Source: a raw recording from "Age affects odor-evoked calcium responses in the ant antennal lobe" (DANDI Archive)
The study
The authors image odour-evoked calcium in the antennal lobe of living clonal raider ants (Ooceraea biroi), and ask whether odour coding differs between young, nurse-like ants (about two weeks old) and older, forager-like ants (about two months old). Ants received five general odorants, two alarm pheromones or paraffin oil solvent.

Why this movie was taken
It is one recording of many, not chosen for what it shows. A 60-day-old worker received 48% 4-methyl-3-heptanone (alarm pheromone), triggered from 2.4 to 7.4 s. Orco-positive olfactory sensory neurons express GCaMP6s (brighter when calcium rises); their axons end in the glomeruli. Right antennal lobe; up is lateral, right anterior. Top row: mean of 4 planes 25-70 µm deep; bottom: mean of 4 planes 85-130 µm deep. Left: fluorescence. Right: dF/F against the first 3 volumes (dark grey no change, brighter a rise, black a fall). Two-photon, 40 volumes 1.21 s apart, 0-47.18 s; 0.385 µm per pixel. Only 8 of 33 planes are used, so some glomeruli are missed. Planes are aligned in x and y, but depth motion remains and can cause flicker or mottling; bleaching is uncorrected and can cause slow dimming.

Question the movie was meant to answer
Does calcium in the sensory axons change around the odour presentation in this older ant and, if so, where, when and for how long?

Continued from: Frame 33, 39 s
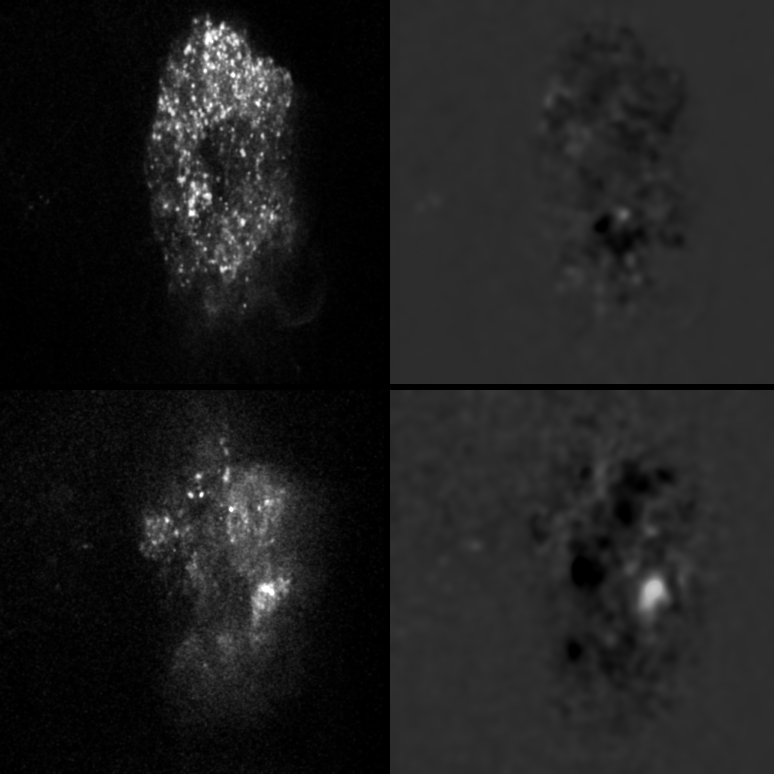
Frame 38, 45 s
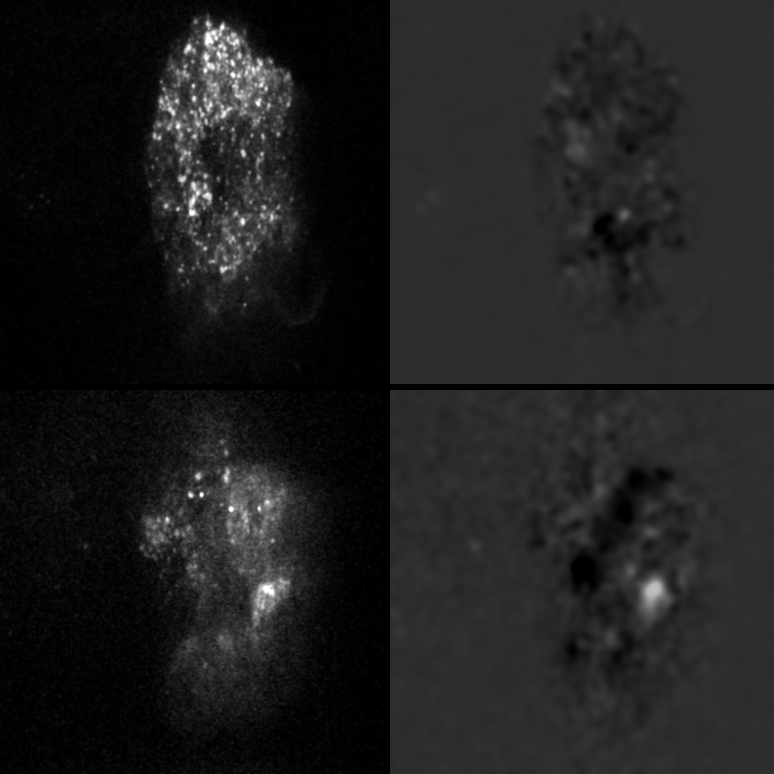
The main responding glomerulus, or small group, still holds raised calcium almost 38 s after the odour command ended, with no return to baseline, but the signal is now sinking. The deep anterior-medial clump weakens to about 60% above baseline and looks more ragged at 41 s, just as dark patches spread through the deep planes. It partly recovers to about 74% at 44 s as they recede, so most of this dip was probably depth movement rather than a pause in firing. At 45 s it is about 70%, below the 80% of 39 s and the 95% plateau of about 15-24 s. The rest of the deep lobe has barely dimmed since 39 s, so sensory input or calcium may be starting to fall, although movement could contribute.

Lingering pheromone or slow calcium clearance could sustain what remains. The lasting dark spots, including the one posterior to the clump, leave open a third contribution: if the tissue never fully returned to its baseline depth, displacement could add a constant offset to the clump's dF/F. The clump's survival through repeated shifts argues against displacement alone.

A faint medial patch in the shallow planes at 44 s is gone by 45 s. A tiny shallow bright point persists inside a dark patch, a pairing that suits displaced terminals better than a new response. Recruitment in the sampled planes remains sparse.

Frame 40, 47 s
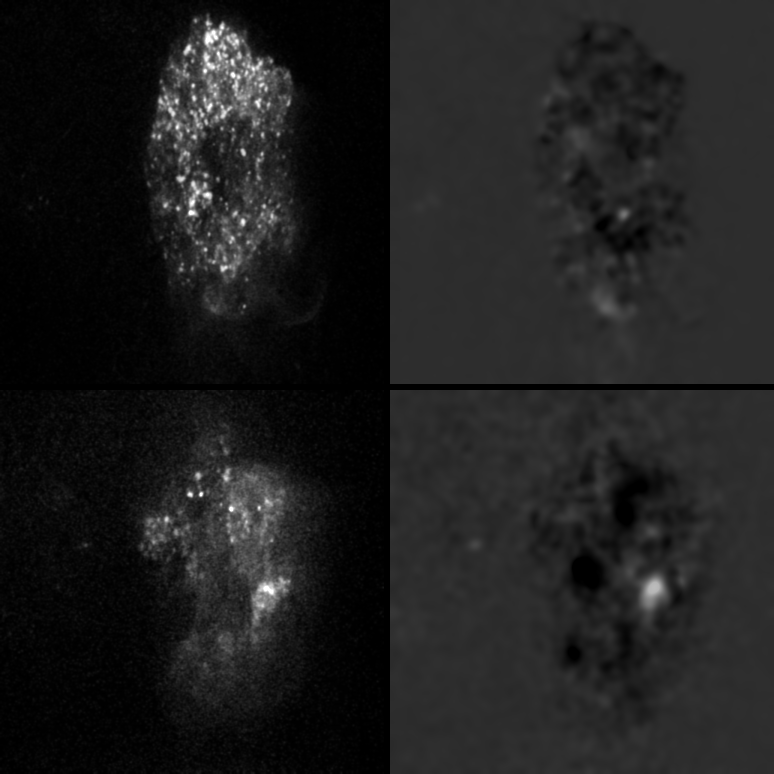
The main responding glomerulus, or small group, still holds raised calcium when the recording ends, almost 40 s after the odour command, so its full recovery is never captured. The deep anterior-medial clump stays in place but is now about 63% above baseline, roughly a third below its plateau. The rest of the deep lobe is about 13% below its own baseline, so bleaching or displacement explains part of this fall. A modest loss of calcium probably explains the rest, although dark mottling spreads around the clump again at 47 s.

The shallow medial focus brightens from almost nothing at 46 s to a rounded outline at 47 s. It has flashed this way repeatedly, so a glomerulus moving through the imaged depth remains likelier than late recruitment. The deep dark spots persist, and displacement, bleaching and lower calcium remain unresolved.

Overall, the alarm pheromone probably drove one strong, slowly fading site and weaker activity just lateral to it, perhaps also along its anterior side. The medial focus faded by about 29 s except when the lobe shifted, so it is insecure. Lingering pheromone, slow receptor shut-off, slow calcium clearance and a lasting depth offset could all prolong the main signal; this recording cannot separate them.

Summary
Odorant receptor–Orco channels in the antenna turn odour into spikes, and calcium entering the axon terminals reports that input to each glomerulus. From 0 to 4 s the dF/F maps showed only baseline-sized fluctuation. At about 5-6 s, 2.4-3.6 s after the trigger, calcium rose in one deep anterior-medial clump, probably one glomerulus or a few neighbours. It reached about 40% above baseline at 6 s, 70% at 7 s and 90% at 10 s, held about 85-98% until 24 s, then sank slowly to 80% at 39 s and 63% at 47 s. Weaker rises of about 15-40% appeared lateral to it and in a narrow strip along its anterior side from about 8-10 s, fading over tens of seconds. A deep medial focus at 5-8 s flickered and faded by 29 s, returning only when the lobe shifted. Most other sampled terminals showed no secure rise. The lobe repeatedly moved in depth, most abruptly at 33 s, which explains much of the mottling and the flashing shallow medial focus. The main clump held its place through these shifts, so its terminals probably carried a real, long-lasting calcium signal.

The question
The movie answers most of this. Calcium rises after the alarm pheromone in the deep anterior-medial clump, starting at about 5-6 s, peaking around 10-24 s and lasting at least 41 s, to the end of the recording. A second trial of the same pheromone in this ant gave the same clump, timing and size, and 48% ethanol gave at most about 16% there, so the response is repeatable and not a general effect of the odour valve. The weak lateral response is also supported by the second trial; the anterior strip could be the clump's own edge. The deep medial and shallow rises are not secure: they did not repeat, or they flashed with movement, some of them in the ethanol trial too. The clump lost about a third of its peak by the end. General dimming of the deep lobe explains part of that, and falling calcium probably the rest. Full recovery is never captured. Unsampled planes could hide other active glomeruli, no solvent trial was compared, and one ant cannot show an age effect.

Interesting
1. The main site's calcium outlasts the odour command by almost 40 s, in two trials in this ant. In two other older ants given the same pheromone, a similarly placed deep site rose by about 45-55% and returned to near baseline by about 30-35 s, so persistence varies. Lingering pheromone, slow calcium clearance or a slow-closing receptor could cause it; in flies a 0.5 s pulse of some odorants keeps one receptor's neurons firing for minutes [PMC4735300], and 5 s odours recruit calcium stores in the terminals [PMC3226658]. I am fairly sure of the persistence, not its cause. Antennal recordings, measured odour clearance and shorter pulses would separate these.

2. Compact, glomerulus-sized dark spots form at depth over terminals visible at rest. The clearest, posterior to the main clump, sinks gradually to about 39% below baseline. Lateral inhibition by the odour is unlikely: in the repeat pheromone trial this site stays near baseline until about 20 s, and in the ethanol trial its fluorescence roughly doubles from about 28 s, long after the odour. Slow displacement, bleaching or spontaneous changes in calcium fit better. A calcium-independent reference fluorophore and solvent trials would test this.

3. The lobe moves at about 6-7 s, near response onset, and again at 13 s and 33 s. Muscle contraction could cause this, but an alarm-specific reaction is doubtful, because in the ethanol trial the lobe moves at least as much, from about 4-5 s. A response to the air pulse, or spontaneous movement, is as likely. Filming the antennae and mouthparts during odour and solvent trials would test it.

